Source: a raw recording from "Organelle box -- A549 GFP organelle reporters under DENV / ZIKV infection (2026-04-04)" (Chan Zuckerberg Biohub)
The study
Live A549 human lung adenocarcinoma cells, each well carrying one GFP-tagged organelle marker, were imaged in 3D on a spinning-disk confocal under three conditions: uninfected, Dengue virus or Zika virus, generally one well each per marker.

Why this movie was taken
It is one of 9 Zika virus fields for the NCLN marker, all from well C3, in a collection made to compare organelles across conditions; it was not chosen for what it shows and may be uneventful. Left panel: GFP-tagged NCLN, a marker for endoplasmic reticulum, as a maximum projection that may not span the whole cell depth; gamma 0.7, fixed contrast, brightest parts can saturate. Right panel: label-free phase of the same field, one plane. Five frames, at 0, 6, 12, 18 and 24 h after the first; 0.352 µm per pixel. Filming began a few hours after virus was added; the exact delay and dose are not given. No channel reports which cells are infected. Cells can move, divide or detach unseen between frames. Bleaching, drift and focus are uncorrected. Fields of one well may overlap and are not independent replicates.

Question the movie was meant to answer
Do the ER marker's distribution and brightness, and the cells' shape and number, change over 24 h in the Zika virus well, and if so how, compared with uninfected and Dengue virus fields?

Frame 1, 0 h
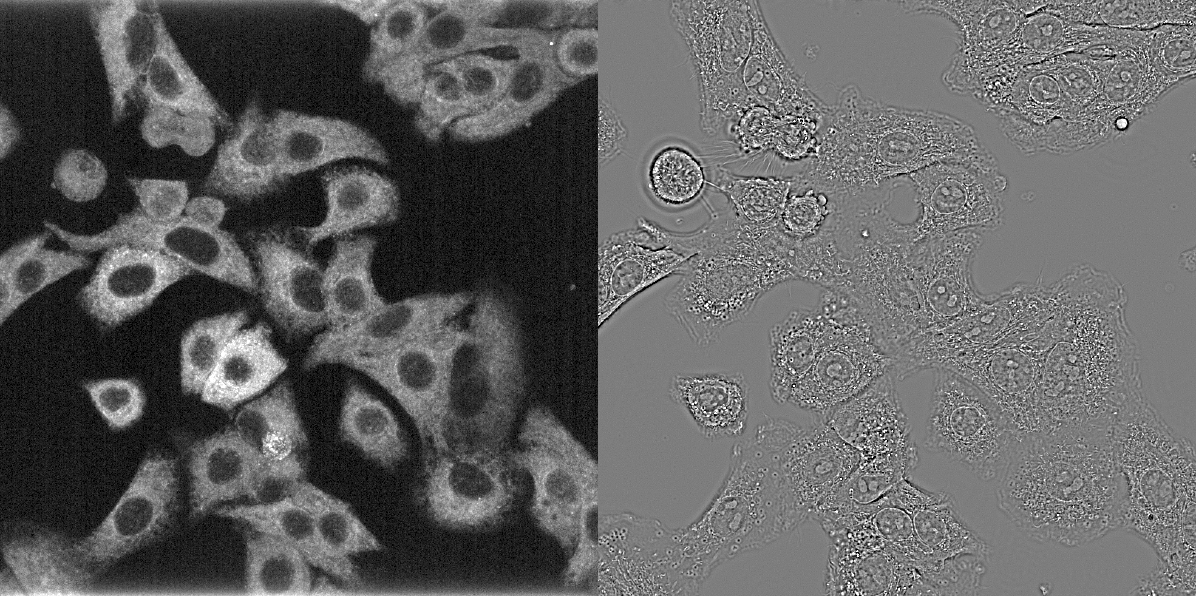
These are A549 lung epithelial cells whose endoplasmic reticulum (ER) is reported by GFP-tagged NCLN (nicalin). From other work, nicalin is a membrane protein that partners with NOMO and TMEM147 at the Sec61 translocon, helping ribosomes insert multi-spanning proteins (PMC7505659). Zika virus depends on this organelle: its RNA is translated there into a membrane-threaded polyprotein, and its replication compartments form as invaginations of ER membrane, often gathering beside the nucleus. The experiment asks whether 24 h in the virus-treated well redistributes or dims the marker, or alters cell shape and number.

A few hours after virus addition, most cells are spread and attached in loose islands, covering about half the field. Nicalin fills their cytoplasm as a fine, mottled network around nuclei that exclude it, with no obvious juxtanuclear mass of the kind expected from advanced ER remodelling. Its level differs between neighbours, notably in one bright pair, which could reflect expression or cell thickness. The population is proliferating: one cell is in cytokinesis, its two blebbing lobes still joined across a cleavage furrow, and a compact pair beside it has probably just divided. Nearby, a cell has rounded up, tethered by thin retraction fibres, and is probably in mitosis. One cell carries a bright granular cluster of unknown origin. Nothing here identifies infected cells, so this is best treated as the baseline.

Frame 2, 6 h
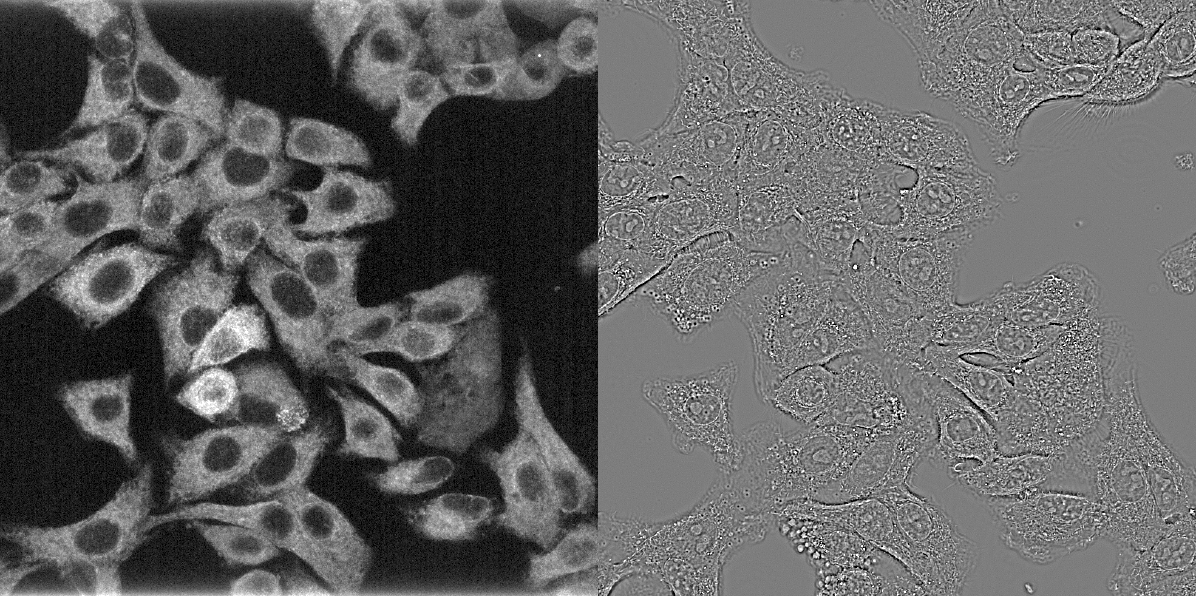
The population is still growing and spreading, with no sign of virus-driven damage across the field. Cells have joined the loose islands into more continuous sheets, and more nuclei now crowd the formerly open area beside the rounded cell. That cell is no longer round, and the cell that was in cytokinesis and the compact pair near it have been replaced by flattened, attached cells. Division has therefore been completed and the daughters have respread, with migration from outside the field possibly adding cells.

The bright pair has become two small, bright cells beside a larger, dimmer one. Probably the brightest cell divided and its former partner spread, so the brightness would follow inherited expression and compact shape rather than infection.

Nicalin remains a fine network around its dark nuclei. One cell in the lower sheet holds it mostly on one side of an off-centre nucleus, which ordinary polarity could explain, and there is no widespread juxtanuclear mass. The granular cluster persists, so it is a lasting structure. In a cell at the lower edge, phase vesicles that were already present at 0 h have enlarged and gathered at the margin, beyond the nicalin network and without a nicalin rim. That favours blebs or vesicles of another origin over the ER-derived vacuoles Zika causes in some cells.

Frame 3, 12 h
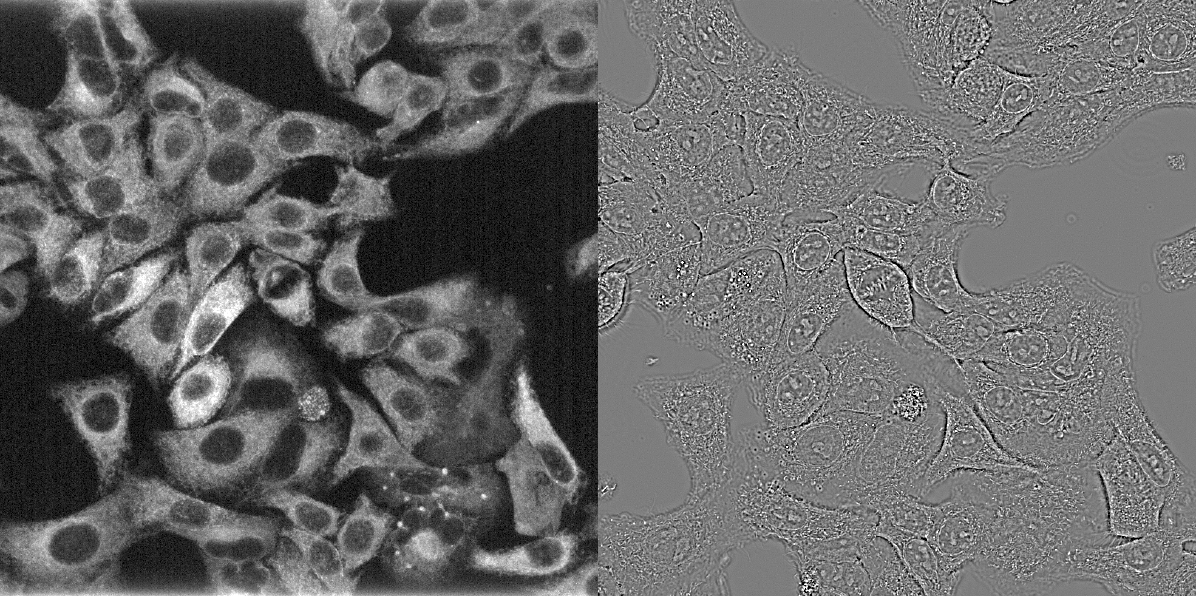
The first clear ER changes that could fit viral remodelling appear now, in a few cells, while the population keeps growing. The strongest is a thin cell near the lower edge, where an ordinary-looking cell lay earlier: its nicalin forms a dense rounded mass ringed by several nicalin-free compartments (nuclear lobes, several nuclei or vacuoles), with bright puncta in an otherwise dim cytoplasm. In two large neighbours by the granular cluster, nicalin sits on one side of a flattened or indented nucleus, and cells in the upper sheet hold brighter patches against flattened or crescent-shaped nuclei. In other work, Zika draws most of the ER into one large compartment that dents the nucleus into a bean shape by 24 h after infection (PMC8699624), and small ER clusters merge into it while the rest of the network thins (PMC10754076). Crowding or thicker juxtanuclear cytoplasm could explain the milder cases, and most cells keep an even network.

Division continues: one cell in the middle of the sheet excludes nicalin from a central zone in which phase shows a row of condensed chromosomes, so it is in mitosis, and a rounded cell at the field's edge is probably mitotic too. The sheets now nearly bridge the gap to the upper island. The bright pair has spread without losing its network. The vesicle patch has mostly gone, so it did not start widespread vacuolation.

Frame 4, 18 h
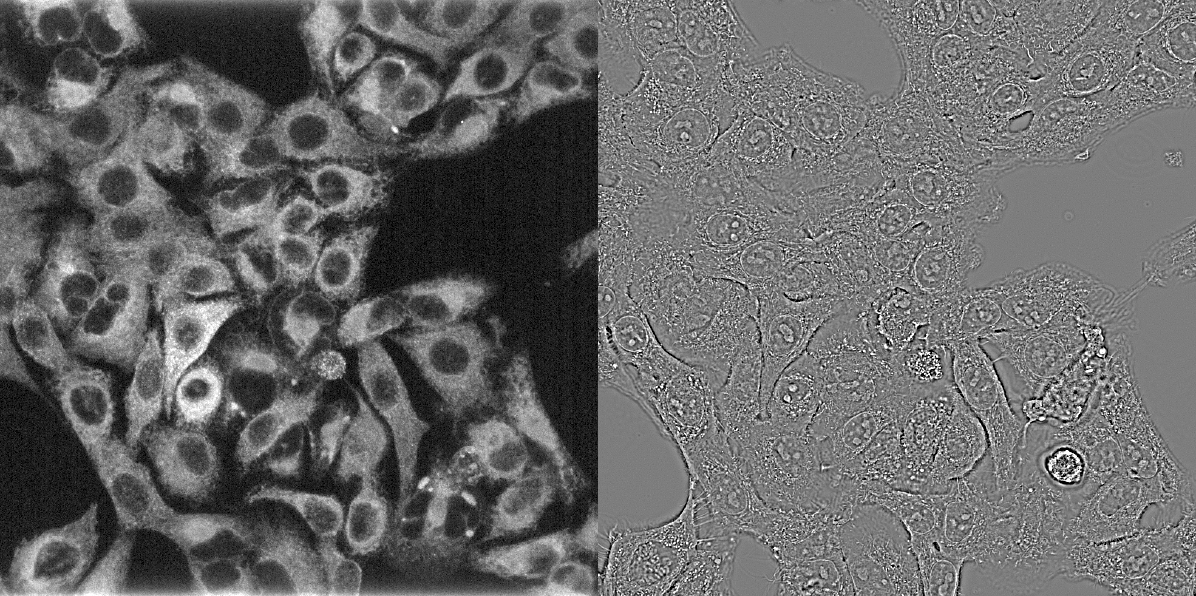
Nicalin redistribution is now spreading to more cells, as expected if Zika is building replication membranes from the ER. In the large cell beside the bright pair, the broad juxtanuclear patch has condensed into a compact bar against the nucleus while the surrounding cytoplasm stays dim. A cell near the granular cluster has a curved nucleus wrapped around a dense nicalin mass, and similar patches lie beside indented or lobed nuclei in both sheets. At the lower edge, the remodelled cell now holds its mass as a column between nicalin-free lobes, with bright rods and globules around it. Their recurrence makes crowding alone a weaker explanation, though infection remains unmarked and many cells keep an even network. Two touching cells each show a large and a small nicalin-free compartment: lobed nuclei, micronuclei or vacuoles.

The first likely deaths appear in the lower sheet. The large, flat, weakly labelled cell at the sheet's open edge is gone as a spread cell, and in its place phase shows shrunken, blebbed remains with little nicalin; probably this cell collapsed since 12 h. Nearby lies a rounded, refractile body, more likely dying than mitotic because its weak nicalin is granular and patchy. The sheets have nonetheless joined the upper island and cover nearly three-quarters of the field, so loss is still local. The mitotic cell's outcome is unclear: the two small cells beside its old place were already there at 12 h, so they need not be its daughters.

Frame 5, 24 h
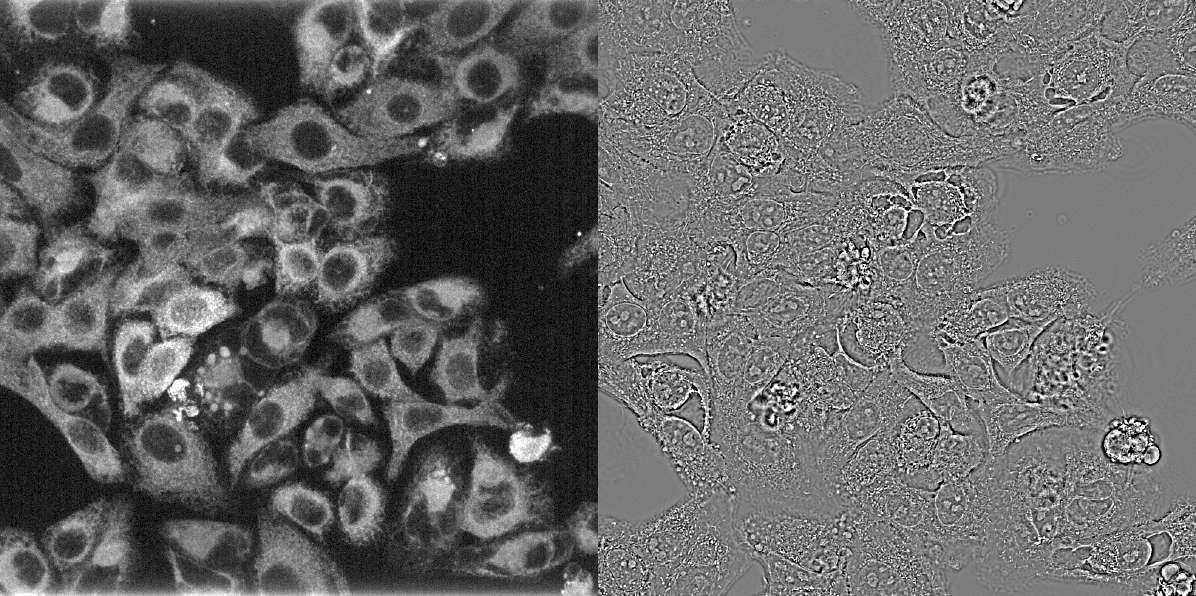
Cell damage now extends beyond the lower sheet, and at least one strongly remodelled cell is breaking down. The large cell with the juxtanuclear bar has lost its network: its nicalin has rounded into globules around a dim remnant, while phase still shows granular cytoplasm there. This fits ER fragmentation, perhaps early in death. The very bright, refractile debris beside it could come from this cell or another. Remodelling does not always end this way within the movie: cells with dense patches in the upper sheet stay attached, and the lower-edge cell keeps a bright mass against nicalin-free lobes. In the cell with the wrapped nucleus, the nicalin mass has become more central, enclosed by a curved or lobed nucleus, as expected if ER membranes keep gathering there.

Phase shows more granular or blebbing clusters across both sheets and clear gaps or vacuoles around some cells of the upper sheet. One rounded, blebbing cell beside the open space is intensely bright, probably from compaction. The cells no longer gain ground: covered area stays near 72%, as it was at 18 h. Zika-induced death is plausible, but unmarked infection and background death keep it unproven.

Many cells retain even networks. The bright pair now appears as three intact cells, suggesting another division, so high nicalin alone does not predict damage. The old granular cluster has left its place, so it was not permanent.

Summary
Nicalin reports the ER, where Zika translates its polyprotein and builds replication compartments from host membrane. At 0 h, a few hours after virus addition, A549 cells formed loose islands with fine, fairly even networks, and one cell was in cytokinesis. By 6 h the dividing and rounded cells had been replaced by spread ones and the population was denser.

At 12 h, while the sheets expanded and cells still entered mitosis, a few cells held nicalin beside indented or crescent-shaped nuclei, and one lower cell had a dense mass ringed by nicalin-free compartments. By 18 h more cells showed such patches; one large cell had a compact juxtanuclear bar within dim cytoplasm, and the first likely deaths appeared, including the apparent collapse of a large, weakly labelled cell. By 24 h the bar cell had fragmented into nicalin globules, other remodelled cells stayed attached, and granular or blebbing cells lay across both sheets.

Many neighbours kept even networks. Gathering of ER into replication membranes fits other work, in which the Zika compartment matures between 12 and 24 h after infection and dents the nucleus (PMC8699624). Infection was never marked here, and cells were followed only by position across six-hour gaps.

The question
Partly. Within this field, nicalin redistributes: networks are mostly even at 0 and 6 h, dense juxtanuclear masses appear at 12 h, and they are more frequent at 18 and 24 h. Locally there are dense masses, dim surroundings and very bright debris. Mean signal over the covered area falls by only about 11% in 24 h, against about 8 and 20% in two uninfected fields, so no virus-specific dimming is shown; bleaching and cell thickness also contribute. Cells cover about 52% of the field at 0 h, 73% at 18 h and 72% at 24 h, so growth stalls as damage appears; net cell loss was not counted.

In two uninfected fields, cover keeps rising to 24 h (33 to 60% and 56 to 88%) and few cells look dead. Some uninfected cells have one-sided nicalin or indented nuclei, so mild cases are not diagnostic, but compact masses within dim cytoplasm were not evident there. A second Zika field shows similar dense masses with bright globules and blebbing cells. Two Dengue fields show blebbing deaths from 6 to 12 h onward and one-sided nicalin patches. The changes therefore go with virus treatment rather than Zika alone, but with one well per condition, few fields and different starting densities, this remains a tendency.

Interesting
1. A nucleus surrounds a nicalin mass at 18 and 24 h, near where a mitotic cell lay at 12 h. ER accumulation could bend a nucleus, but faulty mitotic exit could also trap ER inside a ring-shaped one. Identity is uncertain. Frequent imaging with DNA and viral double-stranded RNA labels would separate these.

2. The brightest nicalin cells stay intact and apparently divide, while a dim neighbour remodels and fragments and another weakly labelled cell collapses. The bright cells may have escaped infection, or abundant nicalin may alter susceptibility; chance is equally possible with so few cells. Comparing viral protein and survival between cells of different nicalin level would test this.

3. A granular nicalin-bright cluster, also granular in phase, persists from 0 to 18 h and is gone from its place at 24 h. It could be engulfed cell remains or an ER-derived autophagic body; its presence at 0 h, and bright granular clusters in an uninfected field at 0 h, make viral remodelling an unlikely origin. Confidence in its nature is low. Lysosome labelling and correlative electron microscopy would test this.

